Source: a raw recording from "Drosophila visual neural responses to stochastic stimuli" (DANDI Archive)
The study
The authors image neurons of the motion-detection circuit in the optic lobe of living fruit flies by two-photon microscopy during visual stimulation. They alter ion channel expression in single cell types to ask how input timing relates to the speed tuning of the direction-selective cells T4 (light edges) and T5 (dark edges).

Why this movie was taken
It is one of many recordings made to compare manipulated flies with controls. By its label (T4T5_GC6f_Mi1) this female is a genetic control: Mi1 driver, no manipulation. T4 and T5 express GCaMP6f, brighter when calcium rises. Left: fluorescence, fixed contrast. Right: dF/F against each pixel's 25th percentile in this clip, -28.7% (black) to +311.9% (white), dim pixels damped. The clip covers 0 to 59.69 s, only the first 780 of 12762 raw frames, 4 averaged per frame (about 0.31 s at the stated 13 Hz; the series header says 3 Hz, taken as an error). Smoothed 1 px, enlarged 2x, apparently already motion-corrected, so black margins or jumps may appear; no bleaching correction. Stripes or uniform flicker are probably stray stimulus light. Stimulus identity and times, scale and orientation are not recorded; no structures are labelled.

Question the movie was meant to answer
How does calcium in T4 and T5 neurons of a control fly behave during a visual-stimulus session, where and when?

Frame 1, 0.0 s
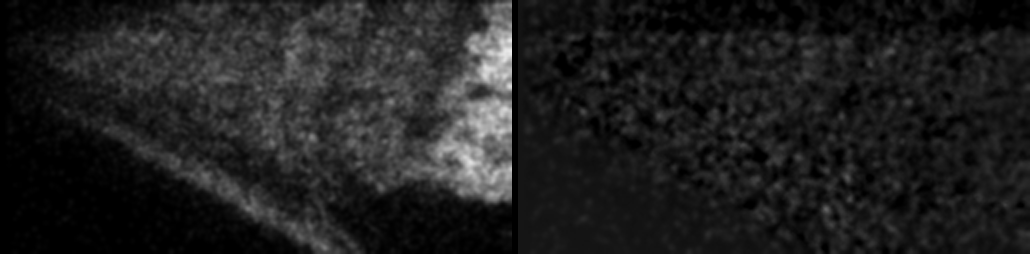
T4 and T5 are the fly's first strongly direction-selective neurons. T4 dendrites in medulla layer 10 collect input from light-edge (ON) cells such as Mi1, and T5 dendrites in lobula layer 1 collect from dark-edge (OFF) cells. Inputs from neighbouring points in space arrive with different delays, so each neuron depolarizes most for motion one way. Calcium then enters, and GCaMP6f brightens within a fraction of a second. Their axons end in four lobula plate layers, each tuned to one of four directions. The study alters channels in input cells to ask whether input timing sets speed tuning; this fly carries the Mi1 driver without manipulation, so it shows the normal circuit.

The broad, finely textured wedge is probably lobula plate neuropil packed with T4/T5 terminals. The thin band beside it, across a dim gap, may be a dendritic layer, and the bright lobed mass may be clustered cell bodies or denser neurites; none of this is labelled. The mass's brightness reflects indicator amount and resting calcium together, so it does not itself mean activity. The neurons now sit near their baseline: dF/F is low and grainy, with no layer or patch rising together, and the isolated specks look like photon noise.

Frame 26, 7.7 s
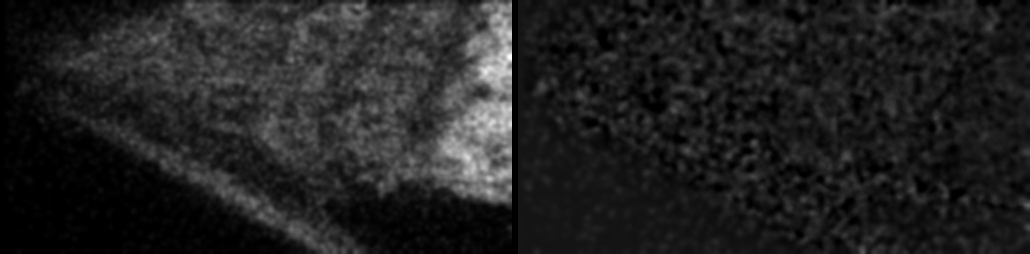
T4 and T5 stay near baseline over these 7.7 s: neither the presumed lobula plate terminals nor the thin neighbouring band brightens together, and the dF/F grain reshuffles from frame to frame as photon noise does. The one brief exception, a thin bright line at about 1.2 s, follows the lower border of the bright mass while its interior stays flat, so it is better read as a small tissue shift than as calcium entry.

Quiet is what this circuit should show when nothing moves in a preferred direction. In other work, T4 and T5 fire little calcium signal to a static or uniform scene, because their inputs must arrive in the right sequence to depolarize them strongly. Probably the screen is blank or still, or the stimulus misses these cells' receptive fields. Steady activity through most of the clip could also hide in the percentile baseline.

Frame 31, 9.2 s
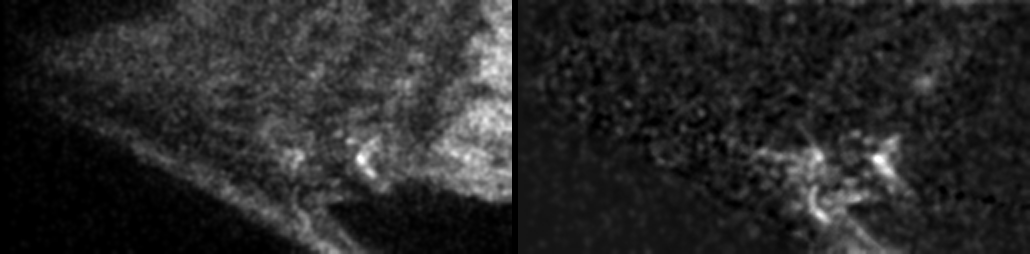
A small group of T4/T5 neurites has probably just taken up calcium, the first strong local signal in this clip. Around 8.6 s GCaMP6f brightens near the lower end of the thin band, with a fainter spot in the wedge beside the bright mass. By 8.9 s a curved process and a separate compact point near the mass stand out, and by 9.2 s both are brighter and joined by thin branches, while the first wedge spot has faded. Most of the wedge and the mass stay flat, so only a few cells seem to be involved.

The screen is probably starting to brighten: stray light in tissue-free areas, steady until about 8 s, has risen by 9.2 s. In other work T4 and T5 hardly respond to full-field flashes (PMC13211874), so a staggered, local onset fits a bright edge entering the view and reaching a few receptive fields, which would make these cells T4. The processes in the formerly dim gap could be their axons. The mass and the outer wedge keep their texture, which argues against a large focus change, although a slight one could contribute.

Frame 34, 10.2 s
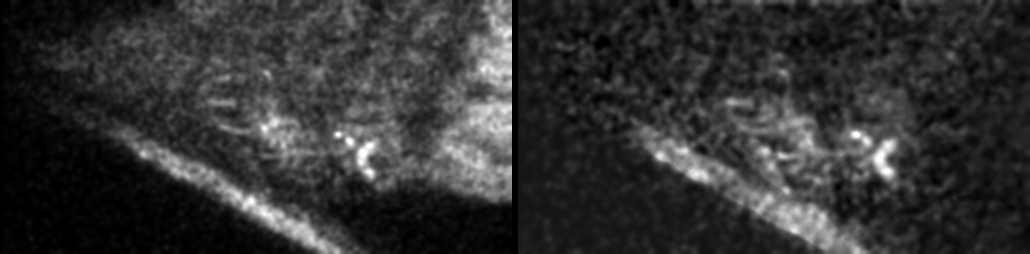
T4 dendrites are probably taking up calcium across many columns, as the thin band brightens along almost its whole length. GCaMP6f in the band is still dim at 9.5 s, rises patchily by 9.8 s and is bright along most of its length at 10.2 s, when even the upper stretch averages about 75% above baseline. The mass and the outer wedge keep their texture and brightness meanwhile, so calcium entry explains the rise better than the brain moving through the focal plane, though a small depth shift cannot be excluded. Stray light keeps climbing, as a bright edge crossing the view would produce. T4 answers such edges and has its dendrites in medulla layer 10 (PMC6338461), so the band may be that layer.

Most of the presumed lobula plate wedge stays flat. That is no contradiction, because each T4 subtype, tuned to one direction, ends in one of four lobula plate layers (PMC6338461), so an edge moving one way should load only part of the terminals. A wedge patch is in fact forming where the curved process gives way to arcs and beads, while the point beside the mass stays bright.

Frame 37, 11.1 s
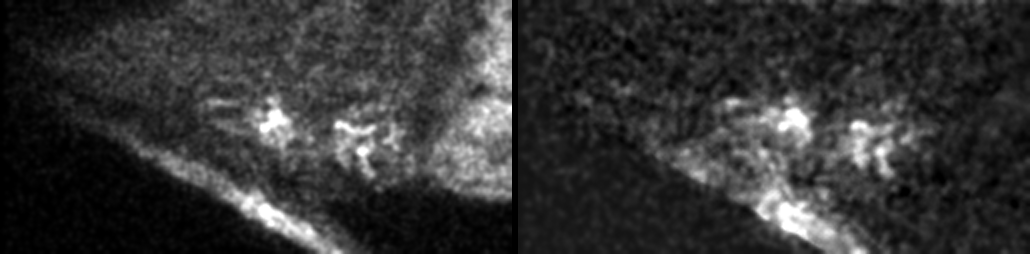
A restricted group of T4/T5 cells now holds raised calcium, probably T4 cells, because stray light shows the screen still brightening. GCaMP6f brightens in a compact wedge patch by 10.5 s, and the patch keeps its place and rough shape through 11.1 s, unlike the shifting arcs before it. Over the same frames, signal in the thin band concentrates in its lower stretch while the upper stretch fades. If the band is a dendritic layer, this would fit drive to a limited set of columns, with the patch as terminals of the same or neighbouring cells. That link is a guess, since no axon can be followed between them.

The cluster beside the bright mass weakens by 10.8 s, then returns at 11.1 s as a differently branched set whose centre lies farther up along the mass. The mass itself barely shifts, so the change is better read as the next cells in the retinotopic map being loaded while a bright edge advances, although a slight depth change could add to it. Most of the wedge stays flat, which argues against a population-wide response.

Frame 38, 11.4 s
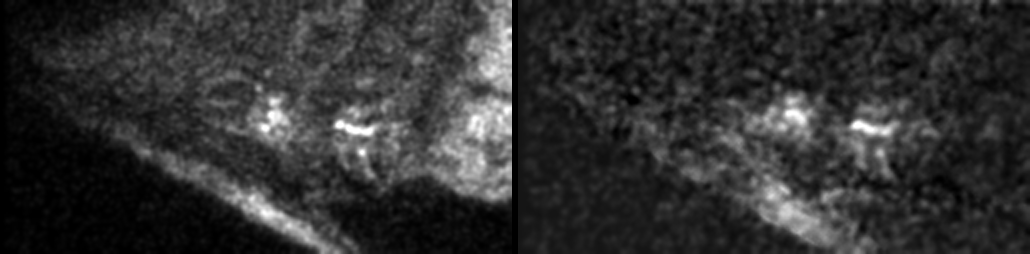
Calcium is probably falling in the T4/T5 neurites that were bright at 11.1 s, while cells farther along the mass still gain it. GCaMP6f in the compact wedge patch dims and shrinks without leaving its place, losing about a quarter of its signal, and the thin band's lower stretch loses about a third together with it. Fading in place over about 0.3 s suits calcium being pumped out and buffered after a brief drive, since GCaMP6f in other neurons decays over a few hundred milliseconds, though one step cannot prove it.

Beside the bright mass, the descending branches dim where they stand, but the process above them brightens into a continuous curved line. The active site has thus moved farther up along the mass, as expected when a bright edge leaves some receptive fields and enters the next; stray light is still rising, so the screen has not finished brightening. A slight depth change could contribute, but the mass holds its position. Most of the wedge remains flat.

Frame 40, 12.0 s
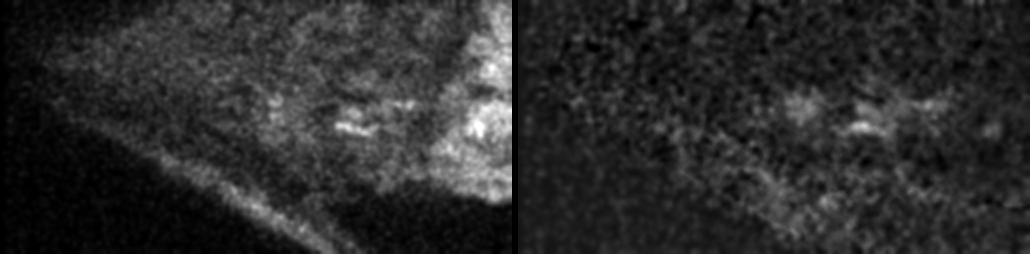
T4 and T5 are probably clearing calcium at most of the sites that were active. Over two successive steps, GCaMP6f in the compact wedge patch dims without leaving its place, and the thin band's lower stretch falls to roughly a quarter of its peak, though it is still above baseline. This strengthens the decay reading of the 11.4 s note. Loss within about 0.6 s suits the end of a brief local drive, with calcium pumped out and the indicator unbinding. Stray light is still rising, so a bright edge has probably passed these receptive fields without yet filling the screen.

Decay is not uniform. Beside the bright mass, the descending branches are largely gone by 11.7 s, but the curved process stays in place and fades more slowly, and a neighbouring process reaching toward the mass grows clearer by 12.0 s. Cells farther along the mass are thus driven later, continuing the same advance. A faint spot also appears inside the mass and could be late, local calcium entry. The patch's beads blur as it dims, so a small focus change may contribute.

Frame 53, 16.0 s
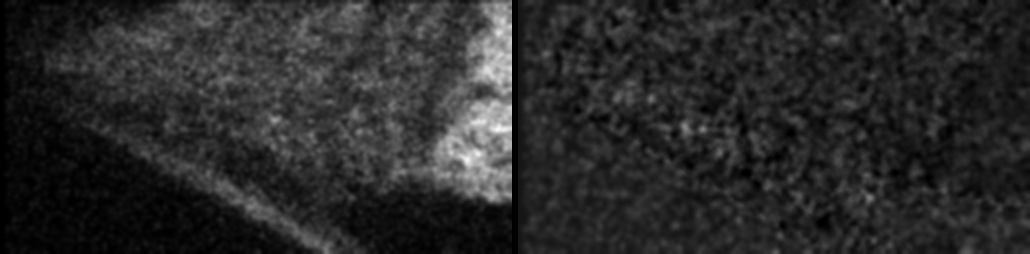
T4 and T5 return to rest, ending an episode of about 4 s. By 12.6 s the compact wedge patch and the curved process are almost gone, and the last signal is a small patch at the mass's edge, farthest along the path the activity took. By 13.2 s dF/F is nearly noise. An edge crossing many receptive fields in turn would explain why the episode lasted 4 s although each site was active for less.

The mass itself responds weakly and late. Its GCaMP6f climbs to about 14% above baseline near 12.9 s, mainly in its lower part, and subsides over about 3 s. A small, slow rise suits cell bodies, which lie in the cortex beside the lobula plate, although the identity is not labelled.

At 14.2 s thin lines trace the wedge's lower border while its interior stays flat, and they are gone by 14.8 s. As at 1.2 s, this looks like a small tissue shift. Stray light levels off near 14 s and stays high, and no further response appears through 16.0 s. The cells are therefore quiet under a steadily bright screen, as expected of neurons driven by motion rather than brightness.

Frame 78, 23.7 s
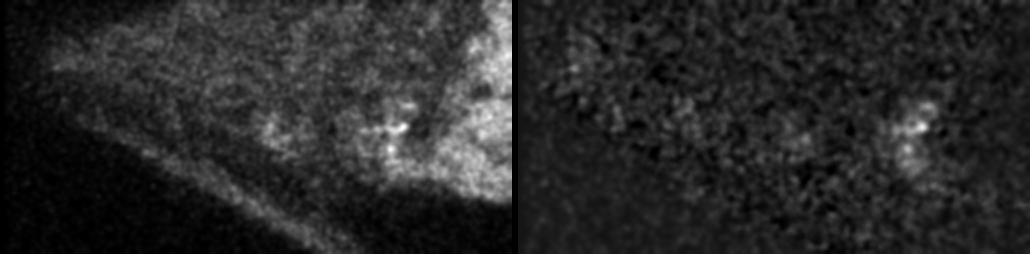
T5 cells beside the bright mass are probably being driven one after another by a dark edge, after the population stayed at rest through 21.2 s. Stray light, steady since about 14 s, begins to fall near 21 s, so the screen is probably darkening. By 21.8 s GCaMP6f brightens in a compact patch beside the mass's lower edge; by 23.1 s beads and short branches appear above it, and by 23.7 s the strongest signal lies farther up along the mass. A weaker rise in the lower wedge peaks near 23.1 to 23.4 s, while most of the wedge stays near baseline.

This steady advance past tissue that barely moves fits an edge crossing neighbouring receptive fields, because T4/T5 terminals keep retinotopic order. The thin band shows no rise, although it rose strongly while the screen brightened. That is what medulla layer 10 should do, since it holds T4 but not T5 dendrites (PMC6338461); the identification remains an inference. Thin border lines at 19.7 and 21.2 s suggest small tissue shifts.

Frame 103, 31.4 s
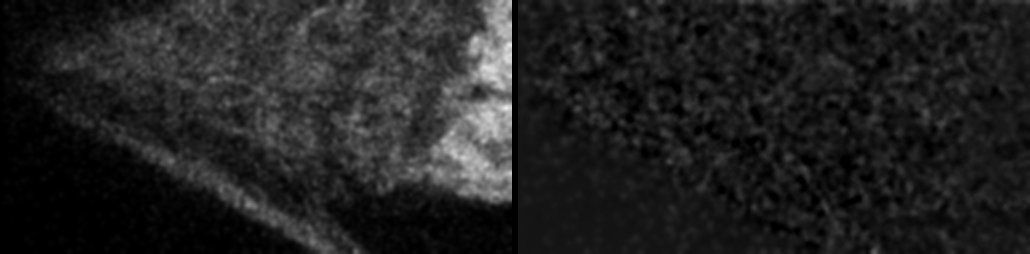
The wave of T5 activity continues along the bright mass and reaches a higher part of the wedge before ending. By 24.6 s the signal has moved farther up along the mass and is fading. From 25.2 s GCaMP6f rises at a new site beyond it, and at 26.2 s this compact spot is strong, with a chain of beads and a thin arc running from near it toward the wedge tip. The beads may be terminal swellings of several neighbouring cells. Because T4/T5 terminals map visual space, an ordered advance over about 5 s suggests one dark edge crossing successive receptive fields; stray light falls through the sweep and reaches its low level near 25.5 s.

The upper part of the mass, next to the last active site, rises by about 16% near 26 to 27 s and fades slowly, much as its lower part did near 12.9 s, which again suits cell bodies of the driven neurons. The active neurites are back near baseline by 27.1 s, and the population stays at rest through 31.4 s under a steadily dark screen. The thin band shows no rise during the sweep, as expected if it holds T4 dendrites.

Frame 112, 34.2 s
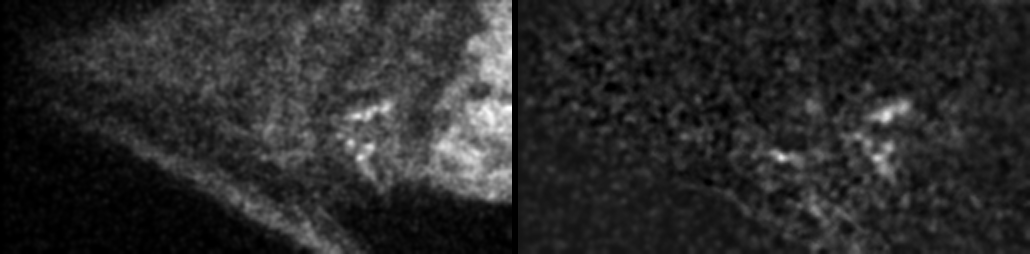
A few T4 neurites beside the bright mass are probably being driven, as the screen brightens again. The cells stay at rest through 32.6 s. By 33.2 s GCaMP6f rises faintly near the lower end of the thin band and in a haze beside the mass. Both strengthen by 33.5 to 33.8 s; by 34.2 s the band-end process is fading while an elongated neurite and a bead cluster beside the mass, plus a spot at the wedge's lower edge, are brightest.

Stray light starts rising near 32.6 to 33 s, and the response begins about 24.6 s after the first one, at the same two sites. A repeated bright edge crossing neighbouring receptive fields would explain both. The order is unlikely to be one signal travelling from dendrite to terminal, since voltage spreads in milliseconds, not several tenths of a second. The band turns more diffuse, with thin lines along its border, so a small shift may alter its appearance, but the brain returning to the same depth by chance would not explain the match to the light.

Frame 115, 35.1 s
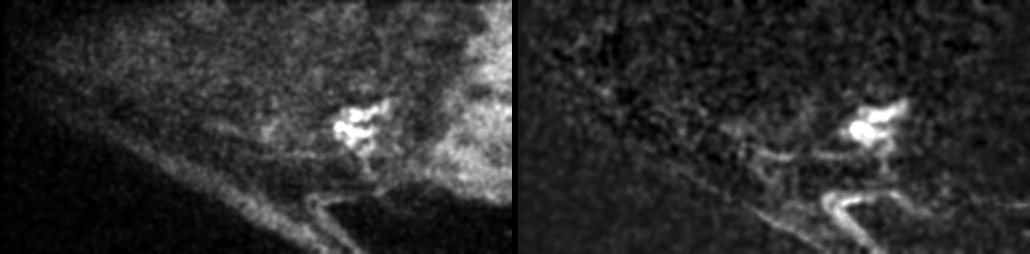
A few T4 neurites beside the bright mass are probably loading more calcium as the screen goes on brightening. The elongated neurite stays in place and brightens from 34.2 to 34.5 s, then stays strong. Below it, separate beads give way to a hooked process by 34.8 s, and by 35.1 s one site at the hook is the brightest in the group, with GCaMP6f high in both views. A stable neurite joined by a later, stronger neighbour fits staggered drive to cells with adjacent receptive fields.

The bent process in the gap between band and mass is harder to read. It starts as a diffuse patch at 34.8 s and sharpens into a hairpin continuous with the mass's lower edge by 35.1 s. It may be a bundle of T4/T5 fibres turning there and filling with calcium. Its absolute fluorescence is low, however, so a small shift could also give it a large dF/F, and lines tracing the band's border show that some shift occurs. The rest of the wedge stays near baseline, so there is no population-wide response.

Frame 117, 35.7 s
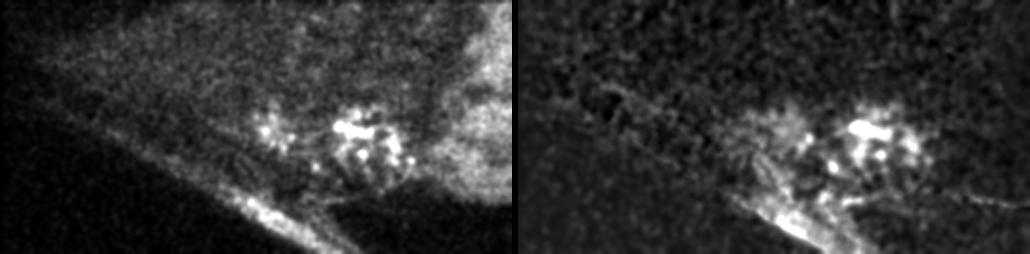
More T4 cells are probably being driven, with calcium rising at several separate sites within about 0.6 s while stray light still shows a brightening screen. GCaMP6f climbs in two steps along the lower stretch of the thin band and in a beaded patch in the lower wedge, while the core of the cluster beside the bright mass stays bright. New beads appear below it and toward the mass by 35.7 s, as its upper branch fades. The beads may be terminal swellings of neighbouring cells with different receptive fields.

Band and wedge patch rose together near 11 s too, also while the screen brightened, and the band stayed flat when it darkened. This supports the band as the T4 dendritic layer and the patch as T4 terminals. Faint oblique fibres now show between them, possibly T4 axons, though none can be followed end to end.

The hairpin breaks into short pieces, and the upper band thins, so a small shift may contribute. Most of the wedge stays near baseline; recruitment remains local.

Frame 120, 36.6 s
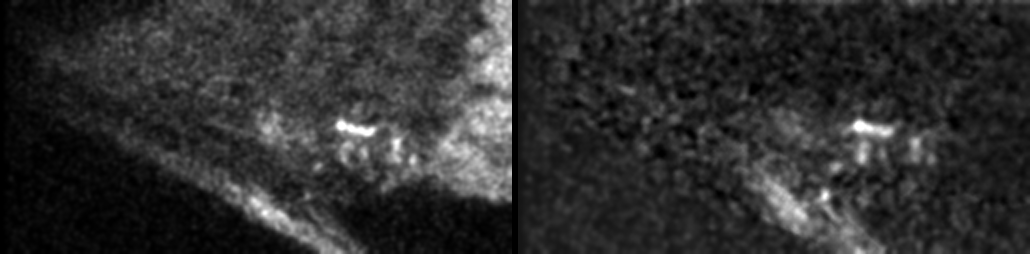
T4/T5 neurites are probably clearing calcium in sequence, after the recruitment seen at 35.7 s. The small beads below the cluster beside the bright mass go first, most of them dimming by 36.0 s. The wedge patch and the lower thin band hold most of their GCaMP6f signal through 36.3 s, the patch even firming slightly, then both drop by 36.6 s, the patch to about half and the band to about two thirds. They also fell together at 11.4 s, so a shared stimulus or neighbouring columns of the same cells could link them.

The elongated neurite keeps its place and shape throughout and only narrows slowly. Its persistence while its neighbours fade argues against a focus change explaining everything, and suggests that its cell is still driven or was loaded more heavily. Display saturation could hide part of its decline. The gap fibres keep changing form, and a new bright point appears there at 36.6 s, so some movement may continue.

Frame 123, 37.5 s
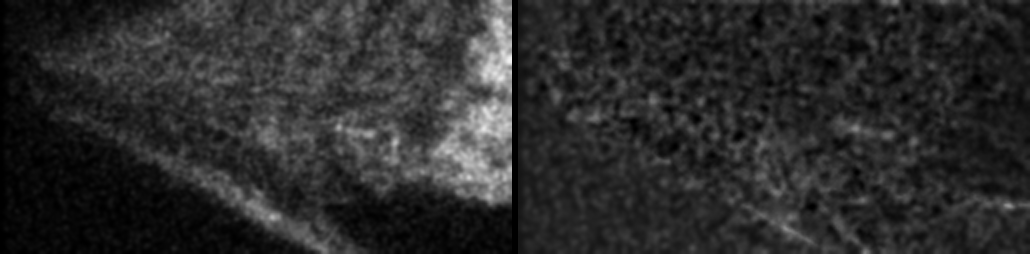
T4/T5 neurites are clearing calcium at nearly all active sites, probably because a bright edge has now passed their receptive fields. The elongated neurite, the longest holdout, loses GCaMP6f signal in place at each step from 36.6 s and is only faintly above baseline by 37.5 s. The branch below it holds through 36.9 s before fading. The lower thin band breaks into patches and falls to a small fraction of its peak, while one wedge bead briefly firms at 36.9 s before the patch fades.

The neurite still shows a dim outline, which favours calcium removal over loss from the focal plane. The gap point and fibres, by contrast, vanish within one step, and thin lines edge the band and the mass by 37.5 s, so some movement continues. This episode lasted about 4 s, like the first, and stray light is close to its high level as it ends, so both probably answer the same kind of stimulus, a bright edge that takes several seconds to fill the screen.

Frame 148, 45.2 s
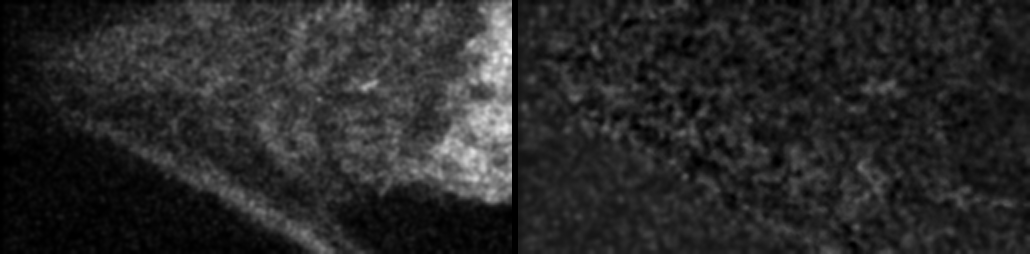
T4 and T5 return to rest and stay there for about 6 s; near the end, a few neurites may be starting to take up calcium again. The elongated neurite beside the bright mass, still faint at 37.5 s, is gone by 38.8 s, so its clearance finished within about a second. From then through 44.0 s dF/F is mostly noise. Stray light stays high and steady over this time, so the cells are silent under an evenly bright screen. The thin band stays visible in raw fluorescence, so its light there is resting GCaMP6f, not activity; the slightly raised dF/F in dim regions is added stray light. Thin lines along the wedge's lower border at 38.8 s again suggest a small tissue shift.

Stray light begins to fall near 44.6 s, as it did near 21 s, so the screen is probably darkening again. At 45.2 s a short streak brightens in the wedge above the elongated neurite's former site, with a faint branched haze lower down, near the mass. Both are weak and seen at one moment only, so they could be early T5 drive or neurites drifting into the plane. The light now follows a cycle of about 24 s, bright and dark in turn.

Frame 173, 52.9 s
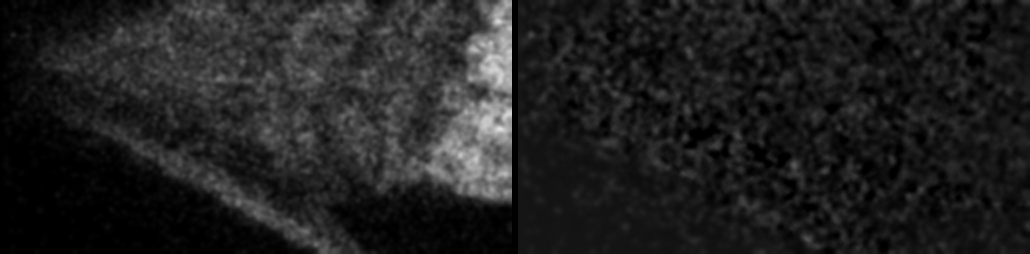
A few T5 neurites beside the bright mass are probably driven by a second dark edge, and then the cells return to rest. GCaMP6f rises in a beaded patch by 46.5 s, while the weak streak and haze of 45.2 s do not persist as they were. By 47.7 s the strongest signal is a compact branched cluster lower down, so activity has moved along the mass in the direction opposite to that of 22 to 26 s. It also runs in a strip slightly farther from the mass. Opposite directions are signalled in separate lobula plate layers, so an edge moving the other way and driving another T5 subtype would explain both differences. Thin oblique fibres brighten in the lower wedge at the same time and could be axons, though a tissue shift could also reveal them.

Stray light falls throughout and settles low near 49.5 s. By 48.6 s little signal remains, by 49.2 s only a trace, and no response follows through 52.9 s. The thin band stays flat, as it did during the earlier darkening, which again fits medulla layer 10 with its T4 dendrites.

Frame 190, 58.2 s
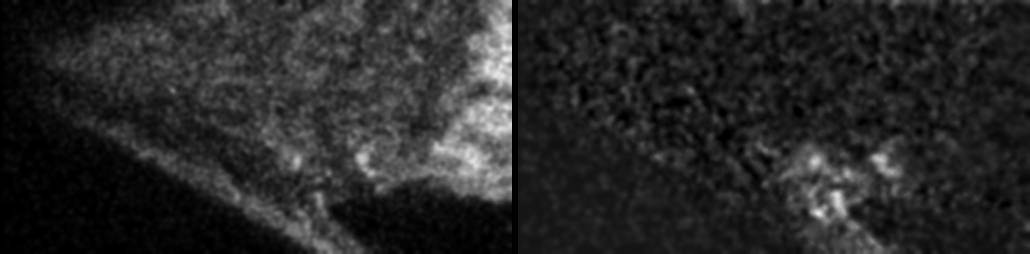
A few T4 neurites beside the bright mass are probably driven again as the screen brightens a third time. The cells rest until about 56.3 s. At 56.6 to 56.9 s a faint signal appears high in the wedge beside the mass and brief bright spots appear at its far upper edge, just as stray light begins to rise; they are nearly gone by 57.2 s. They could be early drive to other cells or a small tissue shift. By 58.2 s GCaMP6f has risen at several sites: a bead in the lower wedge, a hooked piece next to the mass, and short processes joining the lower end of the thin band. Most of the wedge stays flat, so few cells take part.

Stray light has now started rising three times about 24 s apart, each time followed by signal at the lower band end and beside the mass. A repeated bright edge crossing the same receptive fields therefore explains the recurrence better than brain movement would. The band looks more diffuse and processes again appear in the normally dim gap; these may be T4 axons filling with calcium, though a small shift could contribute.

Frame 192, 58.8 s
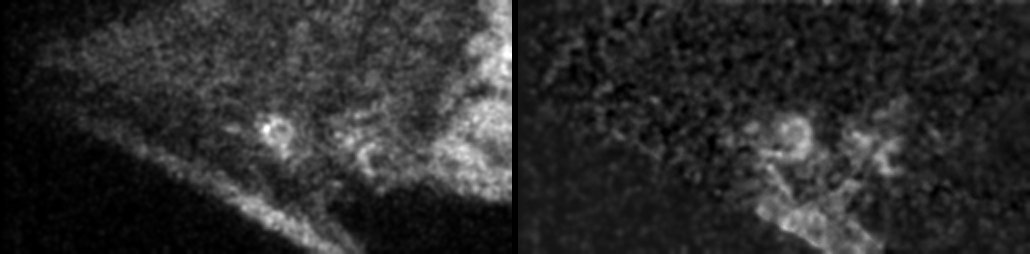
More T4 cells are probably being driven, as calcium rises in the lower thin band and in a wedge patch while stray light keeps climbing. Beside the mass, the hooked neurite is strongest at 58.5 s and weaker by 58.8 s, but cells farther up along the mass are gaining signal, so the activity there is shifting rather than ending. Meanwhile the diffuse wedge signal gathers into a bright ring, and the lower band brightens broadly. The ring may be several terminals lying around a dimmer gap.

Band and wedge patch also rose together, after the first signal beside the mass, near 11 s and 35.7 s, each time while the screen brightened. This repeated order fits one bright edge crossing the same receptive fields. A thin oblique fibre now runs from the band almost to the ring, the best hint yet of a T4 axon linking dendrites to terminals, though it cannot be traced throughout.

The process along the band's inner edge lengthens by 58.5 s, then largely gives way within one step, so a small movement may add to the changes.

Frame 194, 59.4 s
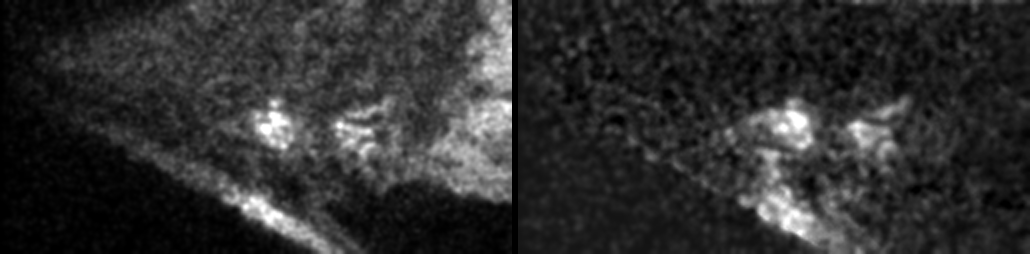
T4 cells at the band and in the wedge patch are probably at or near the peak of their calcium response, as neurites beside the bright mass load in turn. GCaMP6f jumps in the patch and in a short stretch of the lower band by 59.1 s, then largely holds, with the patch resolving into beads. Fast loading of fixed, local sites together fits shared drive to a few columns. This is the third time band and patch have risen together, and each time stray light was rising, as a bright edge would produce.

Beside the mass, the hook fades while a compact bead and a slanting neurite farther along the mass strengthen by 59.4 s. The activity thus advances in the same direction as near 9 to 12 s. The ring also fills in, which weakens the idea of terminals lying around a gap.

The thin oblique fibre is lost by 59.1 s and replaced by a broader, patchy bridge, so a little movement or loading of other fibres probably contributes. Most of the wedge stays flat.

